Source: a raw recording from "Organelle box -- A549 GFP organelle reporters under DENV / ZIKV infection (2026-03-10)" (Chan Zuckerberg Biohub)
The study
Live A549 human lung adenocarcinoma cells, each well carrying one GFP-tagged organelle marker, are imaged in 3D on a spinning-disk confocal in two uninfected wells, a Dengue virus well and a Zika virus well. The collection allows organelle markers and cell appearance to be compared across these conditions over time.

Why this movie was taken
It is one uninfected control field (well B5) of many with this marker; nobody chose it for what it shows, and it may be uneventful. Left panel: GFP-tagged G3BP1, a marker for stress granules, as the archive's maximum projection, which may not span the whole cell depth. Right panel: label-free phase of the same field, one plane, reconstructed from brightfield. There are 4 frames, at 0, 6, 12 and 18 h after the first; no virus was added to this well. Scale 0.353 µm per pixel. Fluorescence is reduced in size and shown with gamma 0.7 and fixed contrast; the brightest parts can saturate. Bleaching, drift and focus are not corrected. Cells can move, divide or detach unseen between frames, so following individual cells is uncertain. Predicted nucleus and membrane channels are not shown.

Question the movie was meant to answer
Without virus, how are the G3BP1 signal and the cells' number, shape and arrangement at each time point, and does any of this change over 18 h?

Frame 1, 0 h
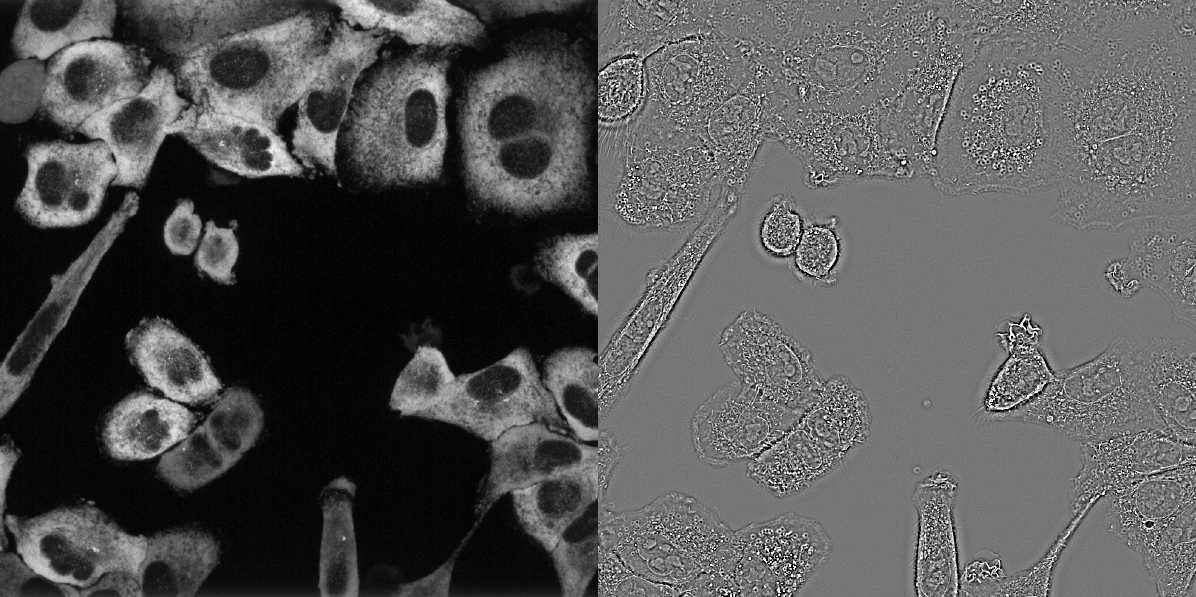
These A549 cells hold G3BP1 in its resting, dispersed state, as expected if translation is running without acute stress. G3BP1 is a cytosolic RNA-binding protein. In other work, when stress blocks translation initiation, often through eIF2α phosphorylation, mRNA released from polysomes binds G3BP1 and drives its condensation into stress granules. Dengue and Zika viruses are reported to interfere with this response (PMC6613768), so this uninfected well gives the baseline for GFP-G3BP1 and for cell growth and shape.

Here G3BP1 fills the cytoplasm with a fine, mottled texture and is largely excluded from the nuclei. A few cells carry tiny bright puncta, notably one with a multilobed nucleus, but these are too few and small to indicate a general stress granule response. Cells differ in brightness, probably through unequal tag expression and cell thickness.

The population is already dividing: a rounded cell at the upper left edge is filled evenly with G3BP1, shows no dark nucleus and is anchored by retraction fibres, so it is probably in mitosis. The culture is subconfluent, with about 38% of the field open substrate; flat, spread cells form islands, while a few are narrow and elongated. Two small, compact cells lie side by side in the gap, possibly daughters of a recent division that have not yet respread, though poorly attached cells could look similar. One broad cell appears binucleate and others have lobed nuclei, nuclear irregularities that are not unusual in a cancer line.

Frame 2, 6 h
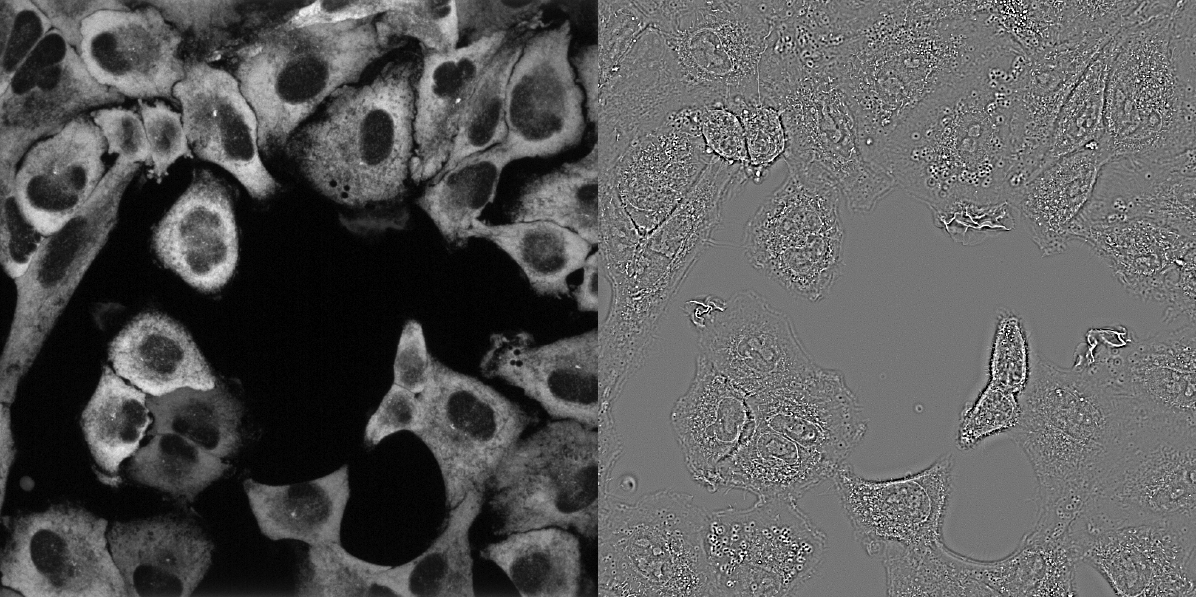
The cells keep G3BP1 dispersed while they migrate and spread, so their cytoplasm shows no sign of a broad stress response. G3BP1 still fills the cytoplasm, with only a minority of cells carrying one or two tiny perinuclear puncta, as at 0 h. Small round voids exclude it in two cells, each near a ruffled edge. In the broad cell they lie among vesicles seen in phase, perhaps lipid or endolysosomal compartments. Most of that cell's vesicles leave no void, and it was already full of them without voids at 0 h, so G3BP1 reveals only a few of them.

Spreading has cut the open substrate from about 38% to about 24% of the field. The elongated cell at the left has broadened and now touches neighbours. The rounded, probably mitotic cell at the upper left edge is no longer there. The compact pair has left the gap, where a larger, flatter cell now sits, and a compact pair with spiky edges is wedged into the island nearby. That pair could be the same cells, viable and attaching, or daughters of the rounded cell. Two small adjoining cells now sit near where one ruffled cell stood, possibly after a division. Crumpled ruffles along the gap contain little G3BP1, fitting thin, actin-driven protrusions with little cytosol. The margins are more continuous, but open substrate remains.

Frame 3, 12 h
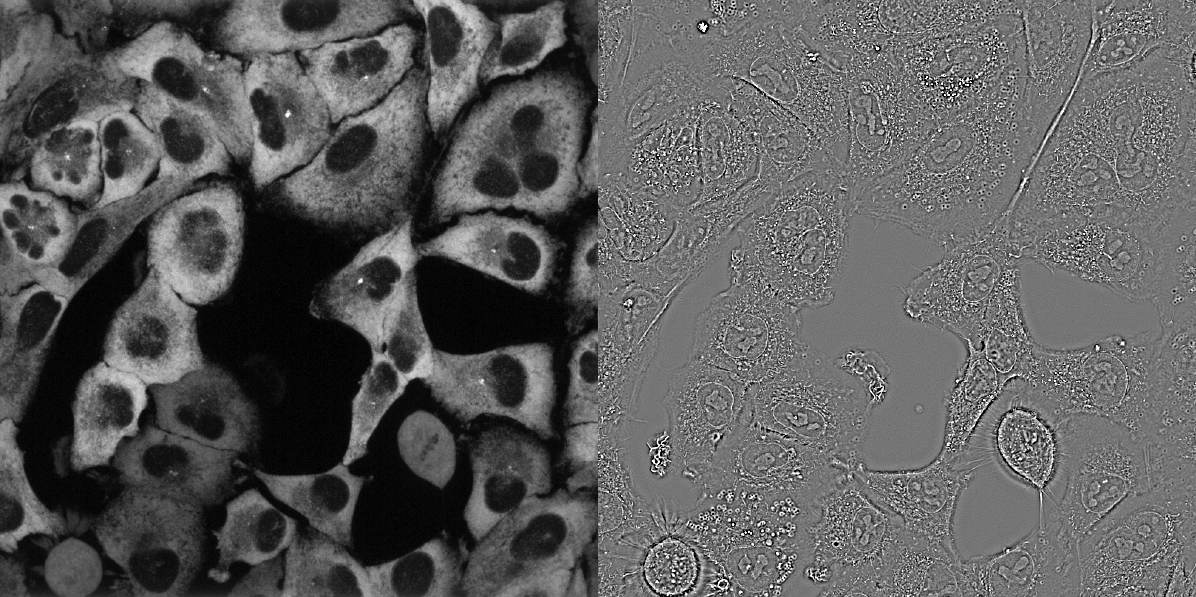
The population is proliferating and closing its gaps, while G3BP1 stays largely dispersed. Two cells have rounded up and are probably in mitosis: one in the lower right opening, the other at the lower left edge. Phase shows them tethered by fine retraction fibres, and G3BP1 fills them with no dark nucleus, as expected once the nuclear envelope breaks down. The oval one has a faint central band of lower signal, plausibly chromosomes at metaphase. Their smooth G3BP1 and intact outlines argue against dying or stressed cells.

Spread cells now bridge the right side of the open substrate, dividing it into smaller spaces, and the left-hand islands have joined; only about 12% of the field remains open. Several cells carry a single bright punctum beside the nucleus, slightly more often than before. One focus per cell, often at a nuclear indentation, suggests a centrosome-associated body or tag aggregate rather than scattered stress granules. Strongly lobed or fragmented nuclei appear at the left. A broad cell at the upper right seems trinucleate, although two of its three nuclear bodies may be lobes of one dumbbell-shaped nucleus. The other broad cell has lost its round voids, yet phase still shows its vesicles, now smaller and scattered through its margin, so missing voids do not mean missing vesicles.

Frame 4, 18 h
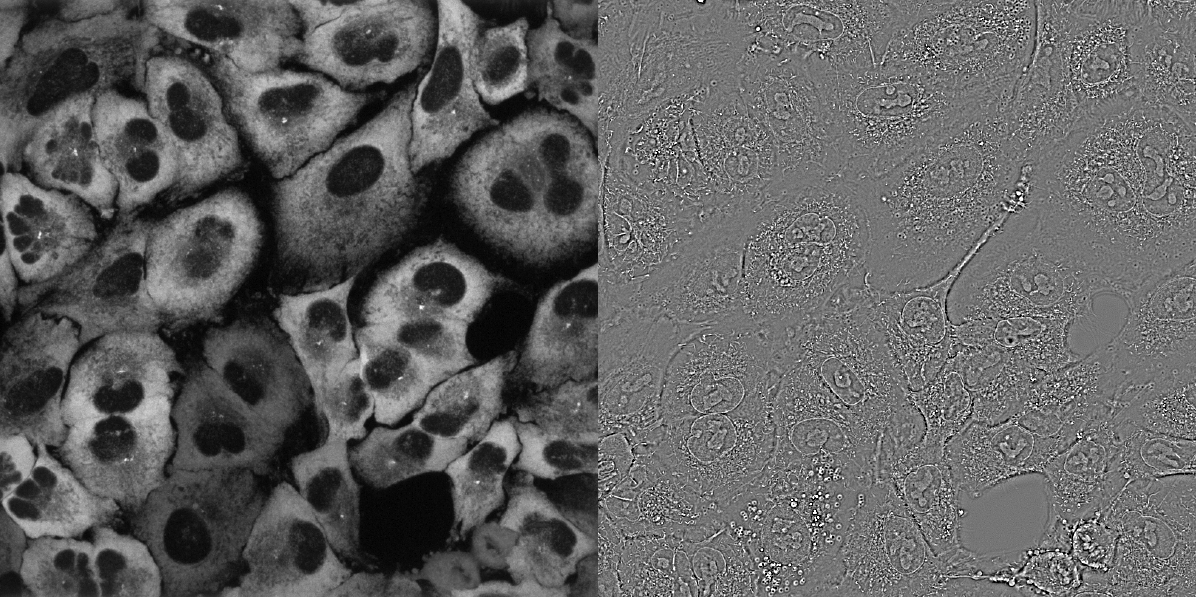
The uninfected population has nearly sealed its sheet: spread cells now fill most of the earlier gaps, leaving two small, smooth-edged openings on the right and only about 2% of the field clearly open. Both rounded mitotic cells have gone from their places. Small adjoining cells near the former metaphase cell could be its daughters, respread and back to excluding G3BP1 from their nuclei, but six hours passed unseen. Division probably continues: two compact, touching cells at the lower right are filled with smooth, rather dim G3BP1 like the earlier mitotic cells, and each contains a narrow dark band instead of a large dark nucleus. The bands fit two separated sets of condensed chromosomes, and blebbed edges are common late in division, so these are probably daughters in late mitosis; one frame cannot exclude detaching cells.

G3BP1 remains dispersed, so crowding has not triggered a general stress granule response. Many cells, more than before, carry one small focus, sometimes doubled, within a slightly dimmer zone beside the nucleus or in its notch. This strengthens the pericentrosomal interpretation, though no centrosome marker confirms it. The cell with three nuclear bodies persists, its G3BP1-rich body now rounder within a dim, probably thin, margin; phase again suggests one round nucleus beside a dumbbell-shaped one.

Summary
G3BP1 is a cytosolic RNA-binding protein. In other work it condenses with untranslated mRNA into stress granules when translation initiation is blocked. In these uninfected A549 cells it stayed mostly dispersed through the cytoplasm and largely outside interphase nuclei in all four frames, consistent with no acute stress, although translation was not measured.

At 0 h the cells formed separate islands around wide open substrate, with a compact pair in the gap and a rounded, probably mitotic cell at the upper left edge. By 6 h that cell was gone from its place, cells had spread and islands had broadened. At 12 h two rounded cells were filled evenly with G3BP1 without a dark nucleus and held by retraction fibres, so they were probably in mitosis; one had a faint central band, plausibly metaphase chromosomes. By 18 h both were gone from their places, and the nearly continuous sheet had two clear openings left. Two touching, blebbed cells then each held a narrow dark band in smooth G3BP1, probably sister chromosome sets late in mitosis. Spreading, migration and probably division together closed the gaps; six-hour intervals prevent separating their contributions.

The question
The movie answers this partly. G3BP1 is dispersed at 0, 6, 12 and 18 h, with no widespread stress granules. The marker can report them: in infected fields of the same experiment, some cells carry dozens of bright granules by 12 to 18 h. The one modest change here is in single perinuclear foci, which are slightly more frequent at 12 h and clearest at 18 h (bright spots about 1.1, 0.9, 1.2 and 1.8 per 1000 µm² of cell area, a few of them at cell edges). Two other control fields show no such rise, so it is not a general trend of uninfected cells. Cell number rises, by eye from about 33 to about 45 cells or parts of cells, but entry from outside the field could contribute. Arrangement changes most clearly, as open substrate falls from about 38% to 24%, 12% and 2% of the field: islands at 0 h, broader contacts at 6 h, bridged gaps at 12 h, a nearly closed sheet at 18 h. Fewer cells are narrow and isolated by then. Uncertain tracking, a projection of possibly incomplete depth and uncorrected intensity preclude division rates or expression trends, and one field cannot represent all controls; the two others also filled in but stayed more open.

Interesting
1. Many cells carry one, sometimes two, G3BP1 foci beside the nucleus, clearest at 18 h. They could be centrosome-associated bodies, tag aggregates or small granules. I am fairly sure of the position, unsure of the identity. Staining for pericentrin, PABP and endogenous G3BP1, with arsenite and cycloheximide treatments, would separate these.

2. Multinucleate or strongly lobed cells occur throughout, including a cell with three nuclear bodies at 12 and 18 h, of which two seem joined as a dumbbell. Failed cytokinesis or chromosome missegregation could produce them, and some may be overlapping cells. I am confident of the abnormal nuclei, not their origin. Minute-scale imaging with histone and membrane markers would test this.

3. Some broad cells have G3BP1-poor margins where phase shows continuous cell texture, notably around the cell with three nuclear bodies at 18 h. Thin lamellae with little cytosol, or neighbours with low expression, could explain this; I favour lamellae, moderately. A membrane dye, free cytosolic fluorophore and full-depth stacks would decide.

